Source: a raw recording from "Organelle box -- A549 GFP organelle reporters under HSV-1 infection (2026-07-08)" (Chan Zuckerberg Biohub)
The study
Live A549 human lung adenocarcinoma cells, each well carrying one GFP-tagged organelle marker, are left uninfected or infected with mCherry-tagged herpes simplex virus 1 (HSV-1) at MOI 3 and imaged on a spinning-disk confocal. The collection lets organelles be followed with and without infection.

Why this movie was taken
It is one of 32 infected fields with this marker (18 are uninfected controls); nobody chose it for what it shows. Four panels show one field. Top left: GFP-tagged TOMM70, marking the mitochondrial outer membrane, as a maximum projection that may not span the cells' whole depth. Top right: label-free phase reconstructed from brightfield, one plane. Bottom left: the virus's mCherry, which fills infected cells, one plane. Bottom right: Hoechst (DNA), one plane. There are only 7 frames, at 0, 3, 6, 9, 12, 15 and 18 h after virus was added, so cells can move, divide or detach unseen between frames. Scale 0.351 µm per pixel. Contrast is fixed, with gamma 0.7; the brightest parts can saturate. Bleaching, drift and focus are not corrected.

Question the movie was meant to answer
Do the mitochondrial marker, cell shape, nuclei and viral mCherry signal change over 18 h after virus is added, and if so when and in which cells?

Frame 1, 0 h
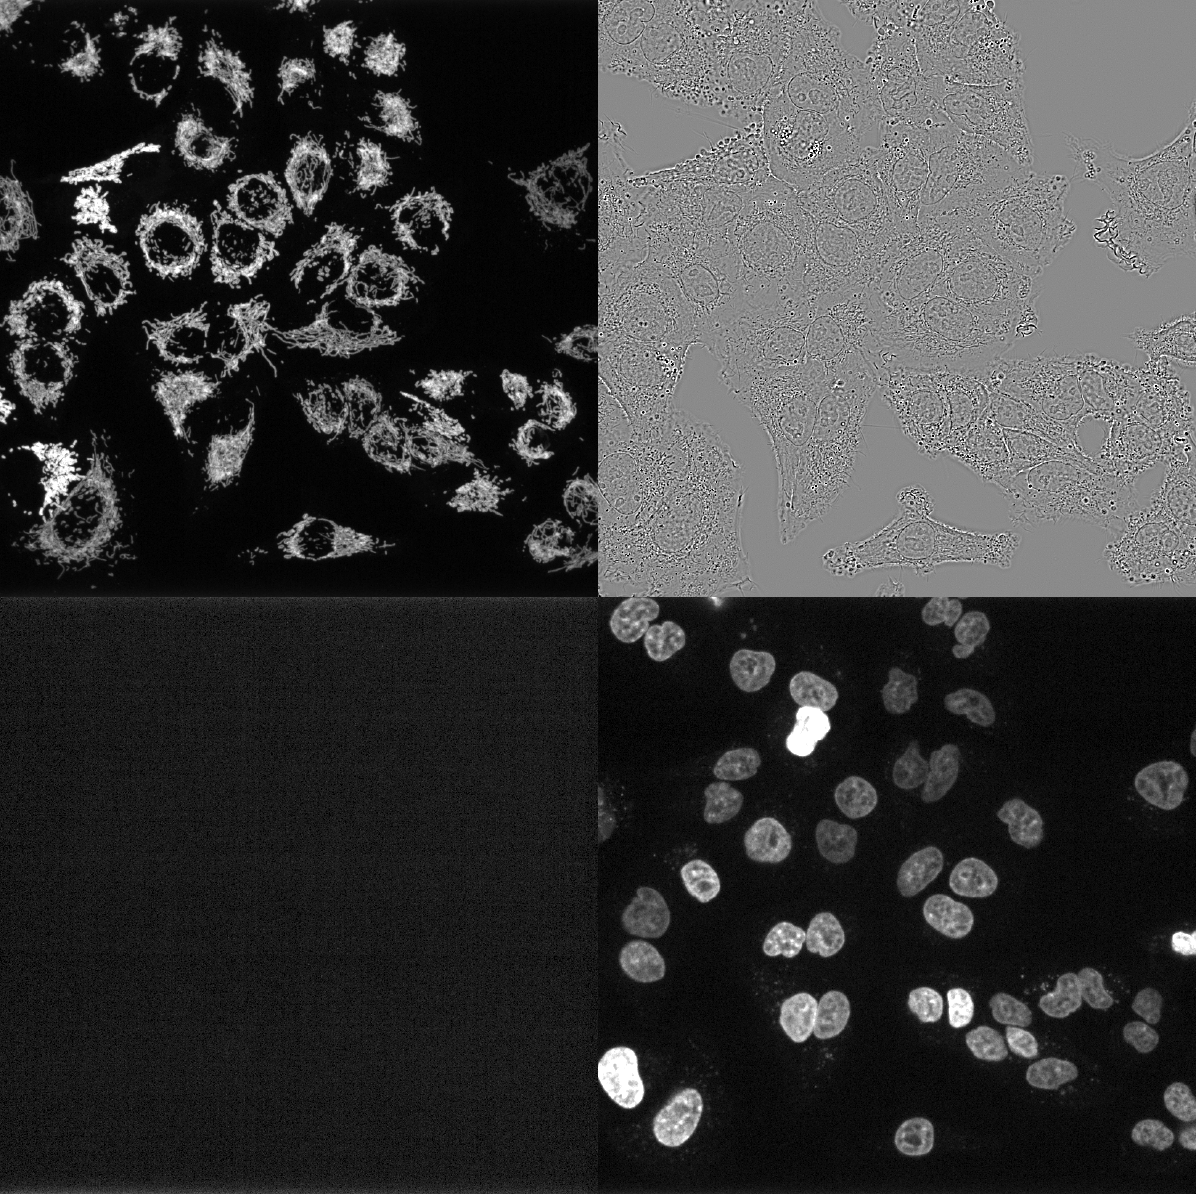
These A549 cells are flat lung epithelial cells growing in islands with open gaps between them, and HSV-1 has only just been added. TOMM70 sits in the mitochondrial outer membrane, where it receives proteins for import and docks chaperone-bound signalling proteins beside the antiviral adaptor MAVS, which has its own membrane anchor. Its GFP tag therefore outlines a network shaped by fusion, fission and transport along microtubules. HSV-1 is known to enter by membrane fusion, travel along microtubules to the nucleus, and there transcribe and replicate its DNA. The experiment asks whether that takeover alters mitochondria, chromatin and cell shape, with mCherry reporting viral gene expression.

At this point the cells look uninfected. The mCherry panel holds only background, as expected before viral proteins accumulate, so it cannot show which cells have taken up virus. Mitochondria form threads and short rods, often wrapped around the nucleus and reaching outward in spread cells. A few cells carry much more TOMM70-GFP, probably from uneven expression. Most nuclei are smooth ovals with textured chromatin and dark nucleoli. An intensely Hoechst-bright, lobed nucleus lies within a vacuole-rich cell in the upper island; nuclei at two edges of the field are as bright, so strong dye uptake or high DNA content explains this as well as dying would. At MOI 3, Poisson statistics predict about 95% of cells receive at least one infectious particle.

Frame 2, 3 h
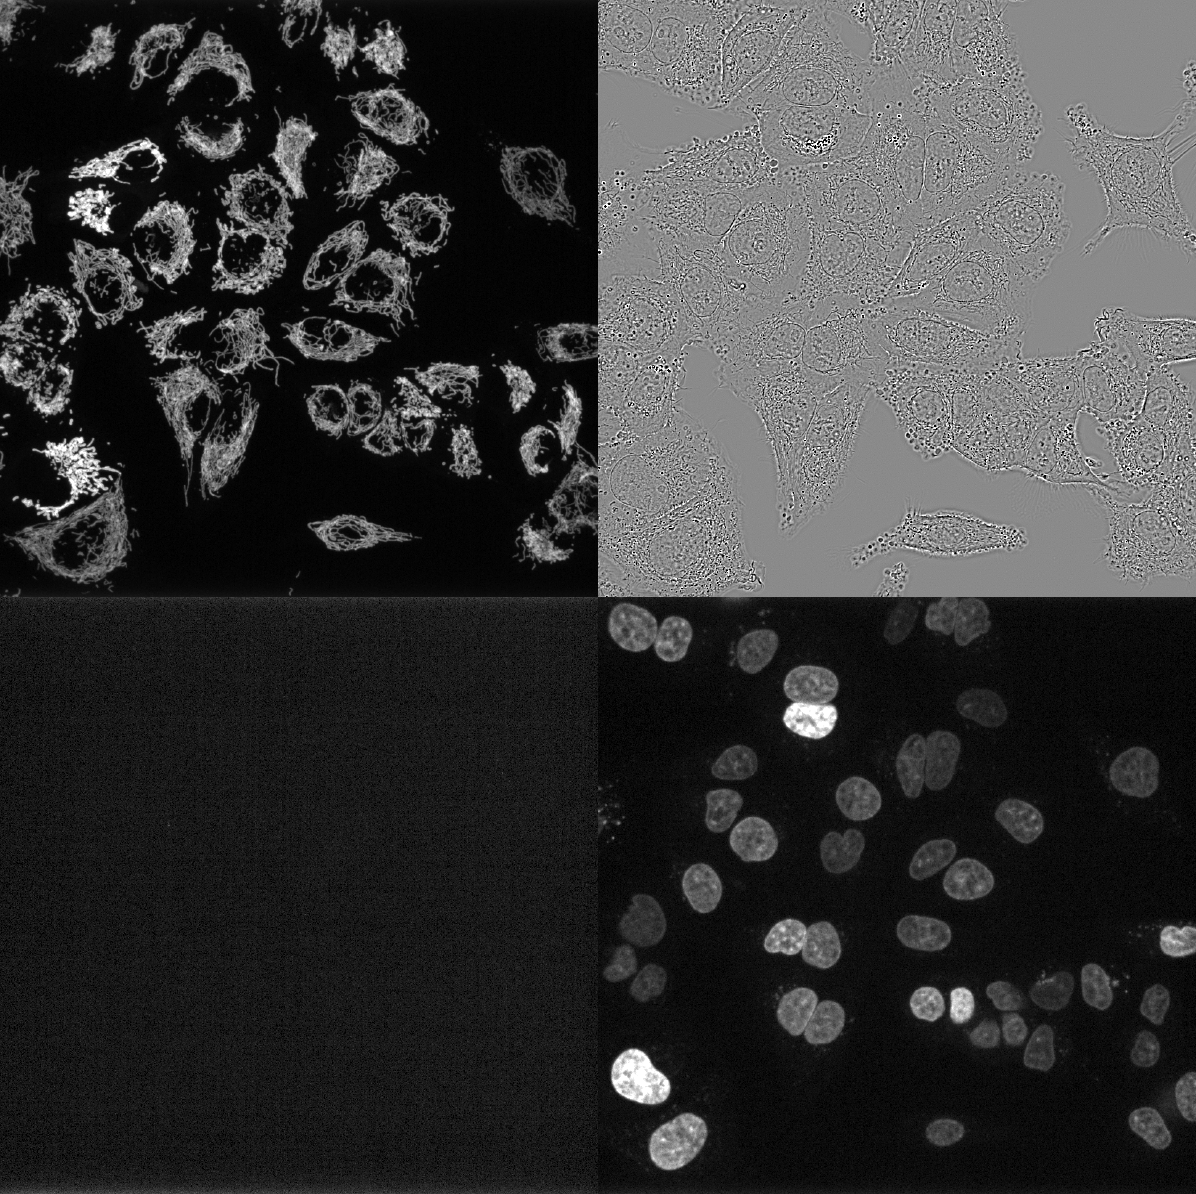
Mitochondria have shifted toward longer, more connected threads in many cells, while the virus remains undetectable by mCherry. The short rods and dense clumps of 0 h have opened into separable filaments, clearest in the elongated cells of the lower island and the spindle cell below it, and free ends per length of network fall by about 15%. This suggests that fusion now outpaces Drp1-driven fission. Two other infected fields lengthen less (5–8%) and three uninfected fields hardly at all (about 2%), so an early response to virus or its inoculum is likelier than the imaging itself. In fibroblasts, longer mitochondria were reported from 4 h of HSV-1 infection (PMC11045090). HSV-1 is known to start immediate-early transcription by this time, but mCherry may not yet have accumulated enough to show.

Cells still migrate and spread: the isolated cell at the right extends pointed processes, and the spindle cell has narrowed. At the left edge, two small nuclei replace one larger nucleus, consistent with an unseen division. The Hoechst-bright, lobed nucleus is now oval with textured chromatin and its cell remains attached, which argues against it dying.

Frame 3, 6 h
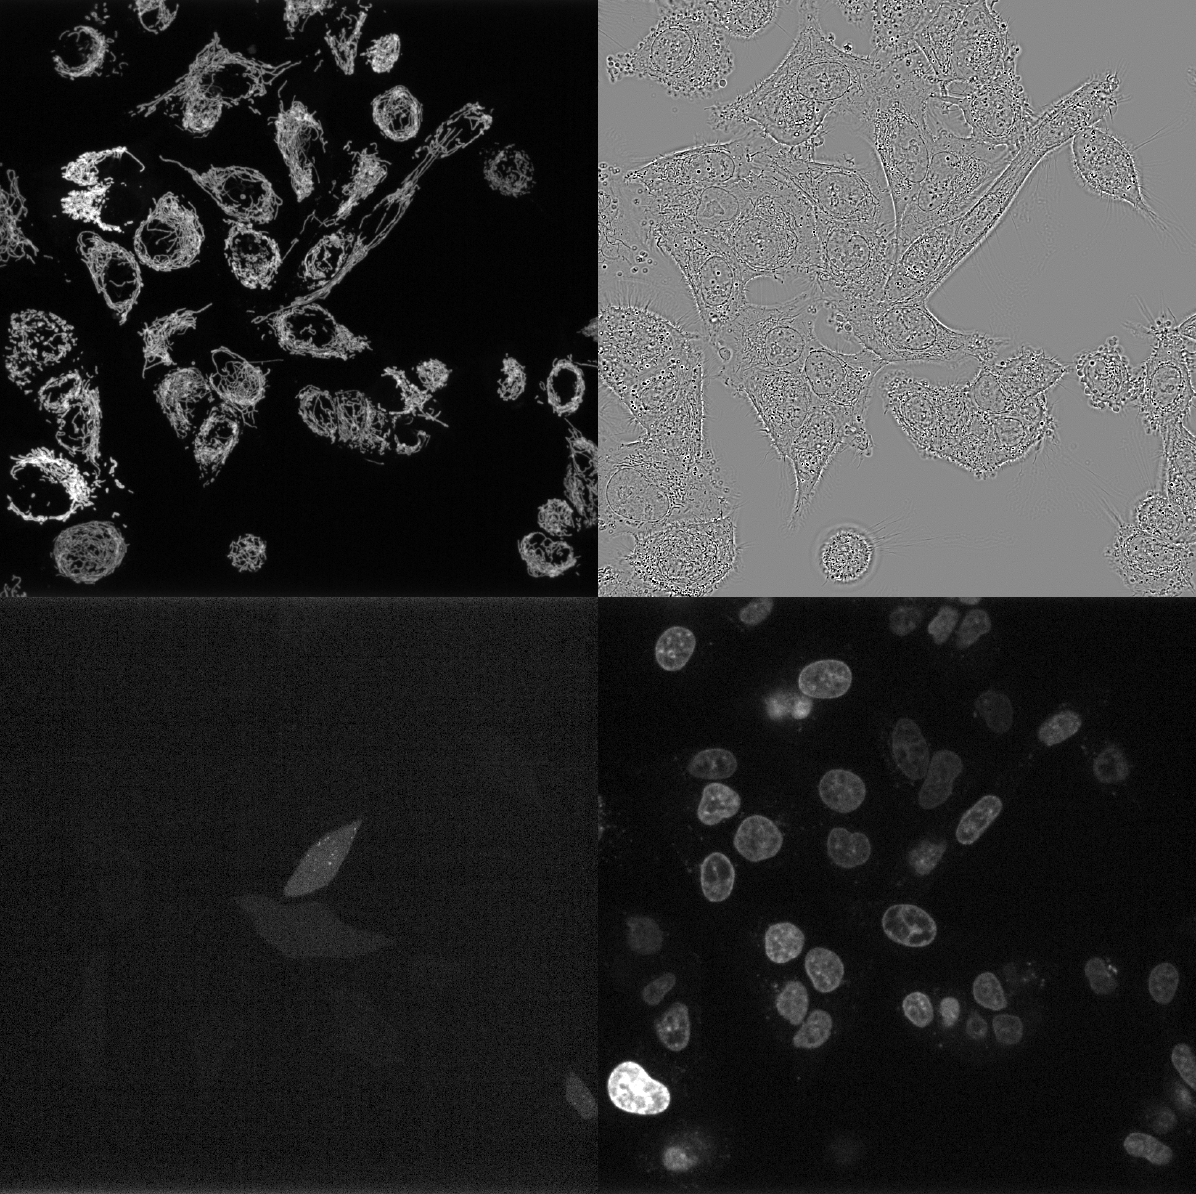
HSV-1 gene expression has become detectable, clearly in three cells. mCherry fills one spindle-shaped cell in the central island, with small bright puncta, and more weakly its lower neighbour and a cell at the right edge. About six more cells stand only just above background, so many others may be close behind. At MOI 3 most cells should be infected, and in Vero cells infected with an mCherry HSV-1 onset also differs by more than 3 h between cells (PMC5671993).

The weaker central cell's chromatin is drawn into a rim and strands around large Hoechst-poor spaces. Viral replication compartments are known to displace host chromatin this way (PMC6832731), and some cells without clear mCherry look similar, though nucleoli also exclude Hoechst. Both central mCherry-positive cells keep many mitochondrial threads, and networks across the field are longer still than at 3 h, so viral expression has not yet collapsed them.

Many cells retract: cell cover drops from about 77% to 66% of the field, whereas uninfected fields keep filling in, so infection is the likely cause. The lower spindle cell has become a ball with retraction fibres and a compact mitochondrial tangle, suggesting loss of adhesion; mitosis remains possible there, because its nucleus is out of focus. Other cells in the central island stretch into a long spindle along its edge.

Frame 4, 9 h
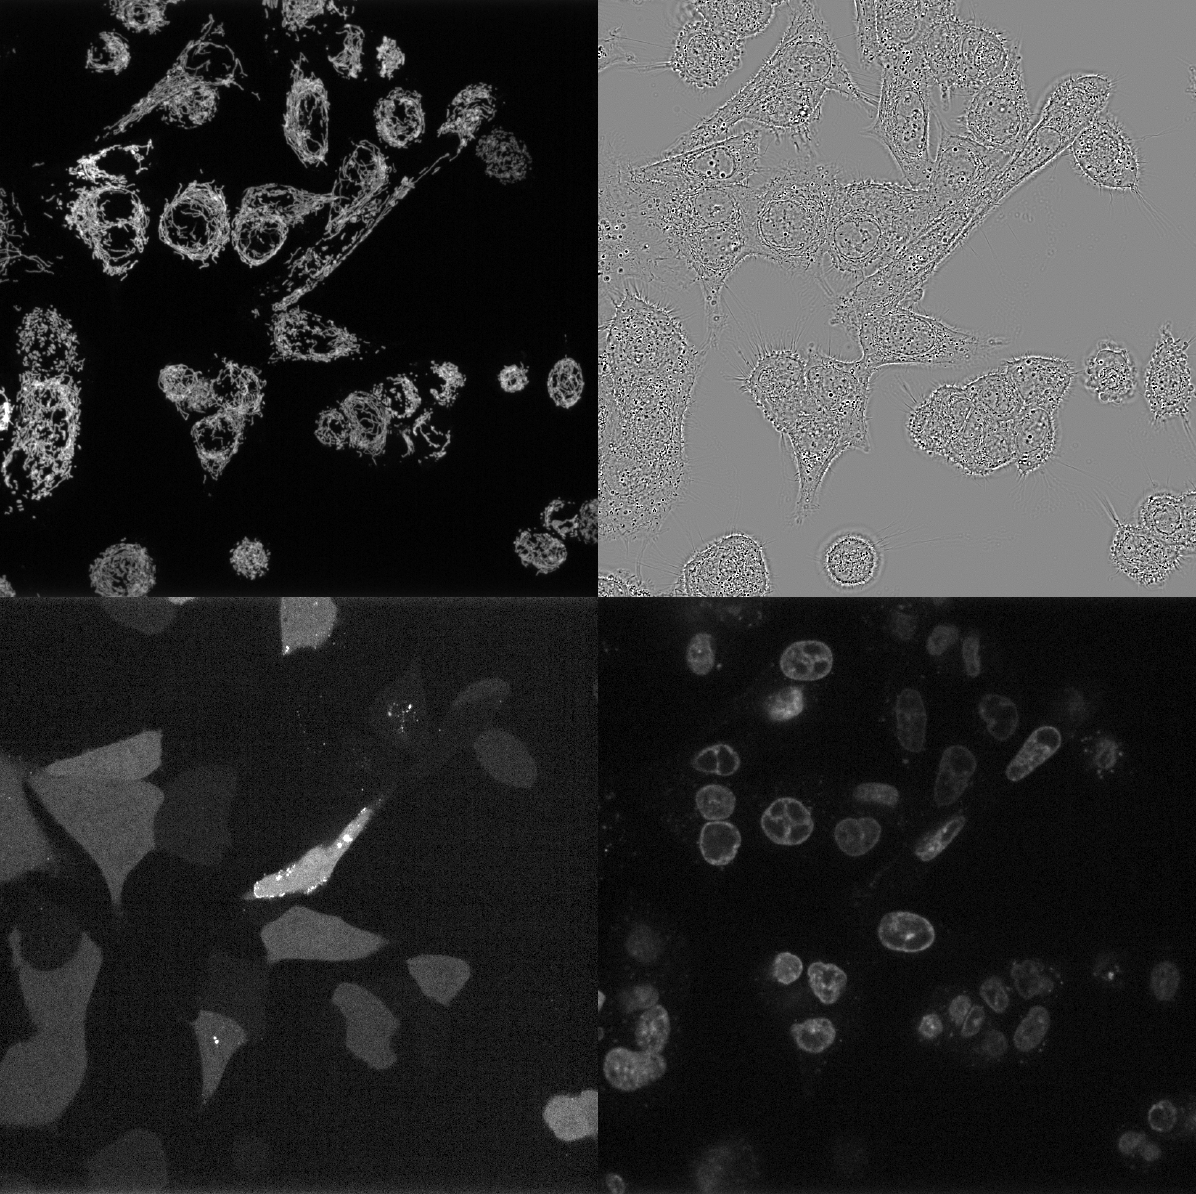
Infection has moved from a few early cells to much of the field, and some infected cells have probably fused. In the left-central island, a cell that carried nearly twice its neighbour's TOMM70-GFP at 6 h now lies against it: their nuclei touch, one mitochondrial collar of intermediate brightness surrounds both, and mCherry is even across them. At the left edge three nuclei likewise share one mCherry level and evenly bright mitochondria. Mixing of cytoplasm and mitochondria is the simplest explanation, probably through viral gB, which can mediate cell–cell fusion (PMC10892784).

Cells elsewhere remain out of step. The leading central spindle cell is brightest, with large puncta of uncertain identity along its edges. Onset across separate islands within 3 h fits staggered expression from the original inoculum better than spread between neighbours, although a fused cell can acquire mCherry from its partner.

Mitochondria in the two central mCherry-positive cells have broken from threads into short rods, suggesting that fission now exceeds fusion there. The link is imperfect: a left-edge cell with little mCherry is also fragmented, and was at 6 h. Several weakly positive cells keep long threads, yet one has chromatin strikingly partitioned around Hoechst-poor spaces, so nuclear remodelling can precede mitochondrial breakup.

The central island has retracted and split. The lower rounded cell remains round, making ordinary mitosis less likely.

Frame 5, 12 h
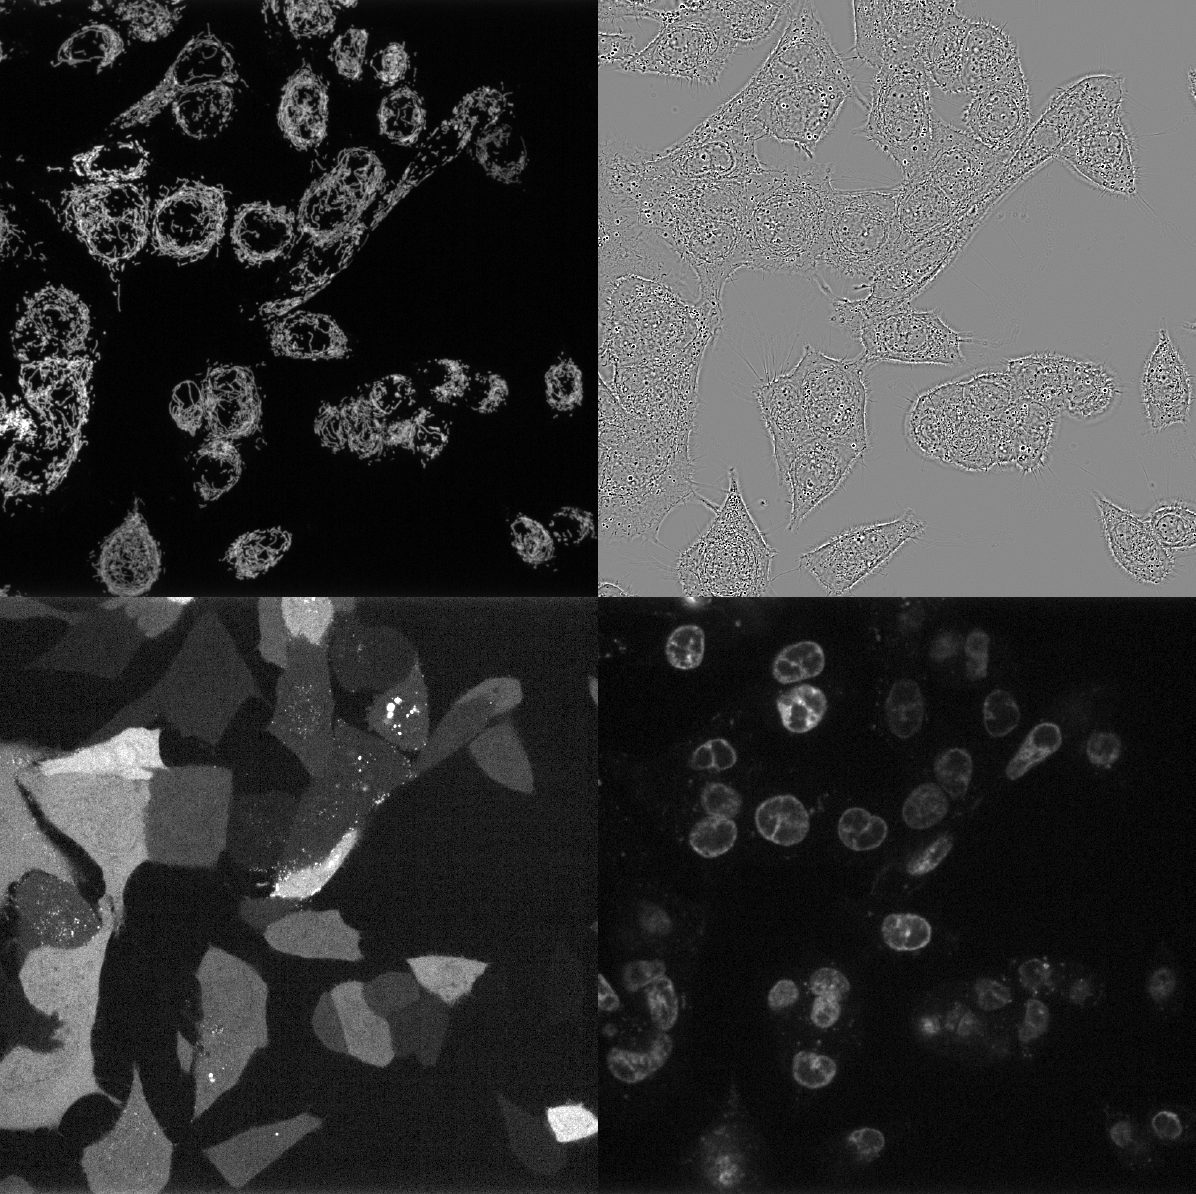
Viral gene expression now reaches nearly every cell, but unevenly. mCherry has risen in most cells that were already positive, and cells that looked negative at 9 h are now dim. Touching neighbours mostly differ sharply along their shared borders, so their cytoplasm is not mixing. Exceptions are the left-central pair and left-edge group, still even throughout, and a new pair in the central island: two cells with separate mitochondria at 9 h now have adjacent nuclei inside one collar and one mCherry level, probably another fusion. In the lower central island a border between dim and brighter areas has gone; that could be fusion, overlap or equal expression.

Infection has not brought progressive rounding. The round lower cell is now mCherry-positive yet has re-spread and its mitochondria have opened out, so its rounding was reversible rather than lasting detachment. The central island has also spread and closed gaps.

Mitochondria often form collars around nuclei, as reported in other HSV-1-infected cells (PMC11045090), though uninfected cells here carry perinuclear rings too, so the collars alone do not mark infection. Many remain threads. Even strongly positive cells keep networks, so mCherry level does not predict fragmentation. Chromatin is partitioned in more nuclei, consistent with expanding replication compartments. Puncta have multiplied in several dim cells, perhaps endolysosomes holding viral or shed material.

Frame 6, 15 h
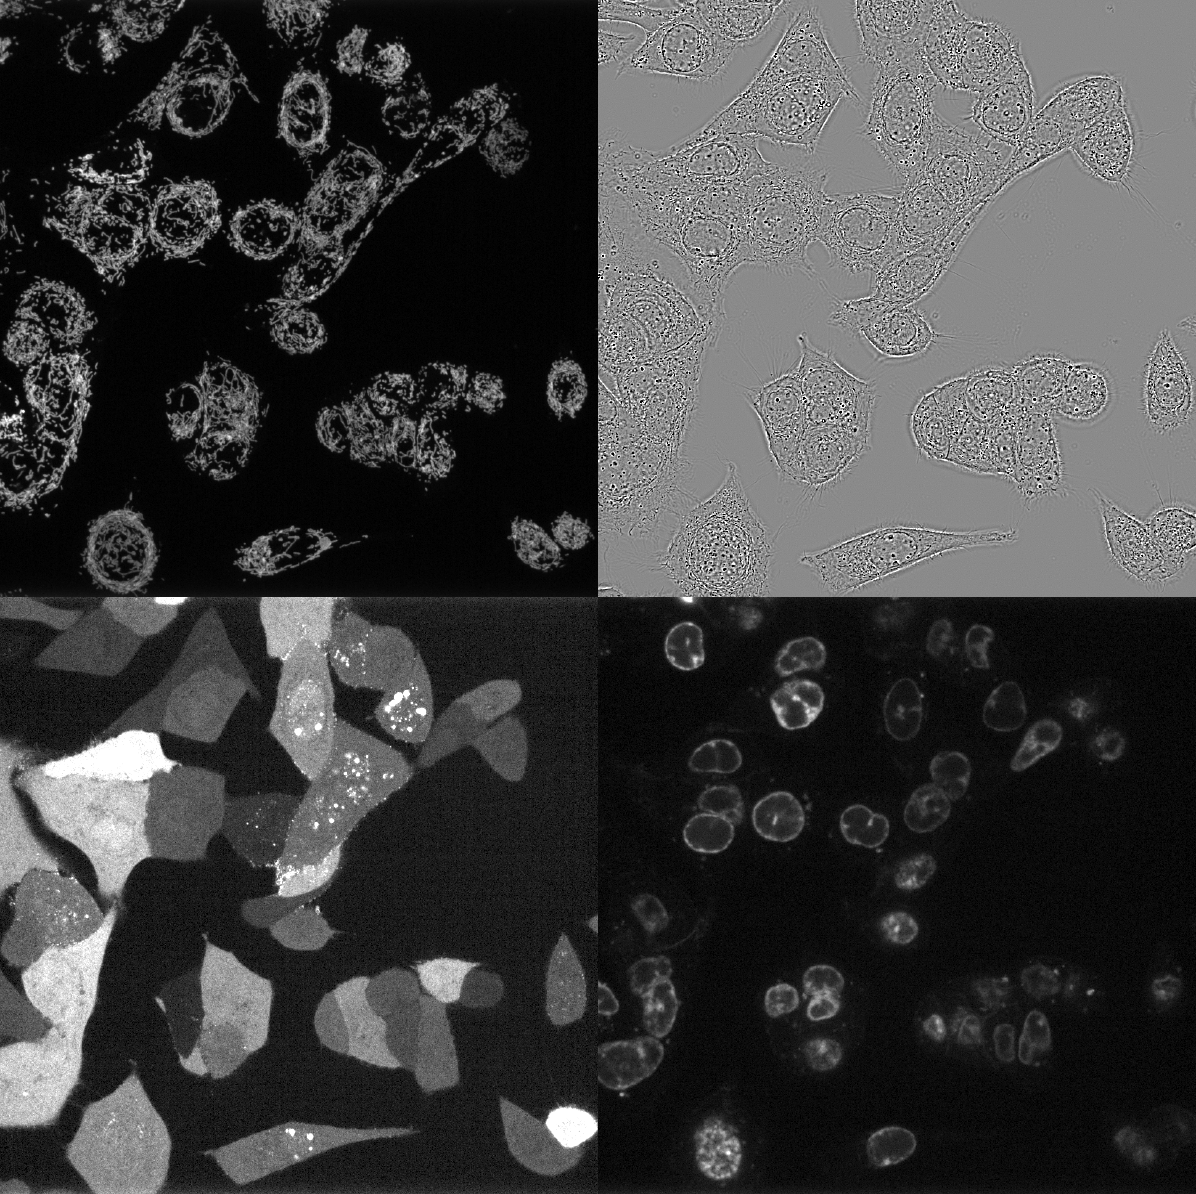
Infected cells are still making or accumulating viral protein without visible loss of attachment or membrane integrity. mCherry rises in most cells, most sharply in the elongated upper-central cell, where it is up several-fold since 12 h and there is now a brighter nuclear region. Its puncta, and those of the binucleate cell below it, have enlarged into blobs; merging endolysosomes or protein aggregates are both possible.

Chromatin remodelling has advanced: in several central and upper-island nuclei, dividing strands have thinned or disappeared, leaving Hoechst mainly as a peripheral rim. Replication compartments have probably enlarged and merged. The lower-left cell's large nucleus, now in focus, instead has coarse speckles, so nuclei remain out of step.

Many mitochondria stay in perinuclear collars, with more short pieces in some cells, yet the lowest spindle cell has elongated and sends threads into its tail. A cell at the central island's lower edge has retracted.

In the lower central island the border lost at 12 h is sharp again, so those two cells had probably overlapped or matched in brightness rather than fused. The left-central pair, by contrast, still shares one even mCherry level and one mitochondrial network, as fusion predicts. The leading spindle cell keeps a sharp border with the binucleate cell above it, at about twice that cell's level.

